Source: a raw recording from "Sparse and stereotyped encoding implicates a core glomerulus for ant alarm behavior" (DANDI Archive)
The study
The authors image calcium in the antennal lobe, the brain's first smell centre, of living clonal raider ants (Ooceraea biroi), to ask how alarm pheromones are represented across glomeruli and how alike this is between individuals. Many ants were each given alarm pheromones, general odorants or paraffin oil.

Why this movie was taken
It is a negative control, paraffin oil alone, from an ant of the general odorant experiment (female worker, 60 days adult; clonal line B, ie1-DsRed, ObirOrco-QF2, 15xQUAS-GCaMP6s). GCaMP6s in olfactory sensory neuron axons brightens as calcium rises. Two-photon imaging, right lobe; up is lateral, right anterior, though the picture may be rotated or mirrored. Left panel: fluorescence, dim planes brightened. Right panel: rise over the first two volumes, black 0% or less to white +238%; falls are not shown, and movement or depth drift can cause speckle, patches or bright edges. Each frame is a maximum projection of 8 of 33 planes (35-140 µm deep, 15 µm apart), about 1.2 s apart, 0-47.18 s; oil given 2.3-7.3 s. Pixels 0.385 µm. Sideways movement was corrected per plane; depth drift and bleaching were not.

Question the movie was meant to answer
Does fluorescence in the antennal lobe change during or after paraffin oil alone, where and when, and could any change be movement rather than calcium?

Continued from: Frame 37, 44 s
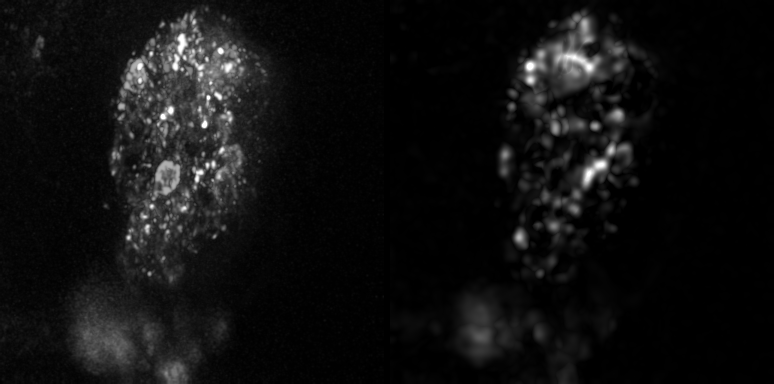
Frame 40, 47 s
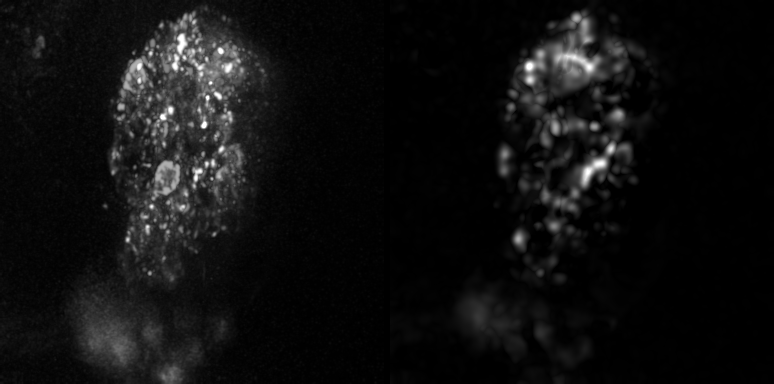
The lobe did not visibly change: it has probably stayed at its displaced depth to the end of the recording, about 40 seconds after the oil ended. The axon terminals keep the lateral patch with its curved band, the posterior-margin spot and the anterior streak at nearly constant strength, and the central glomerulus stays rounded with almost no rise in its body. Small puncta at the medial end rearrange for one volume at 45 s and then return, while the medial haze dims, brightens and dims again, independently of the lobe.

Sensory axons therefore show no clear calcium response to paraffin oil alone. The rises began during delivery, but they vanished and returned long afterwards, together with glomerular shape, as depth shifts predict. Weak or sustained calcium entry could still be hidden, particularly in the anterior streak, and one trial cannot tell whether airflow prompted the first shift.

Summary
Olfactory sensory neurons send axons from the antenna into antennal lobe glomeruli. An odour that activates their receptors would drive calcium into the terminals and brighten GCaMP6s. Here the dominant event was probably movement of the lobe in depth. A small shift was already visible at 1 s, before the oil. Terminals then stayed near baseline for the first two to three seconds of oil, changed slightly at 5 s, and rose across much of the lobe at 6 s as glomerular outlines were redrawn. This displaced state held until 28 s with interruptions: small slips back at 8 and 18 s, a farthest excursion at 23 s, and partial returns at 24 and 27 s that left the central glomerulus rounded. At 29 s the lobe jumped back to, or slightly past, its starting depth. It lay near its starting depth from 31 to 34 s, moved away from 35 s, reached the displaced state by about 39 s and stayed there to 47 s. Glomerular shape and apparent rise usually changed together.

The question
Partly answered. Fluorescence does change, mainly in the lateral patch, the anterior streak and a posterior-margin spot, from 5-6 s during the oil and repeatedly long afterwards. Movement in depth is the likelier cause. The central glomerulus is lobed at 0 and 35 s, when rises are absent or weak, but rounded at 16 and 47 s, when nearly the same pattern appears. At 29 s nearly all of that pattern vanished within one volume. By contrast, a strong ethylpyrazine rise in one glomerulus of this ant lasted to the end of its recording and lost no more than about a fifth in any volume. The streak is as bright during the oil as in later volumes whose glomerular shapes match, so it needs no extra oil-locked calcium. I see no clear calcium response to the oil, but weak or sustained entry could be hidden. The central glomerulus is a poor test of brightness, because its brightest terminals are at the recording's ceiling. The oil may not be needed as a trigger: a shift preceded it, and this ant's isopropanol recording turns toward a similar displaced pattern only seconds after the odour ends. One other ant given oil showed little change, and another showed widespread flicker as its lobe moved.

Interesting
1. The lobe revisits similar positions, holding some for seconds, and this ant's ethylpyrazine recording starts in nearly the same displaced position. Muscle contraction or hemolymph pressure might switch the brain between preferred positions. I am confident of the recurrence, but unsure of the cause. Filming the mouthparts, antennae and abdomen during faster volumetric imaging, with valve-switch-only and no-switch trials, would test it.

2. The central glomerulus shows a bright border around a divided, darker interior when displaced, and the glomerulus brightened by ethylpyrazine in this ant is also a ring. Sensory terminals may concentrate in an outer shell, as stained receptor axons do in honeybees (PMC4148592). A real calcium response could then look like a rim, so rims alone do not show movement. Confidence is moderate to low, because projection mixes depths. A fine-step stack with projection neuron and synapse labelling would show whether a shell exists.

3. The medial haze often changes independently of the lobe, as at 24 s, when it is bright while the lobe's rise collapses. It could be separately moving tissue or changing calcium in Orco-expressing processes. Confidence in the independence is moderate, and in either cause low. Anatomical stacks, a calcium-insensitive marker and sensor-free ants would separate these.

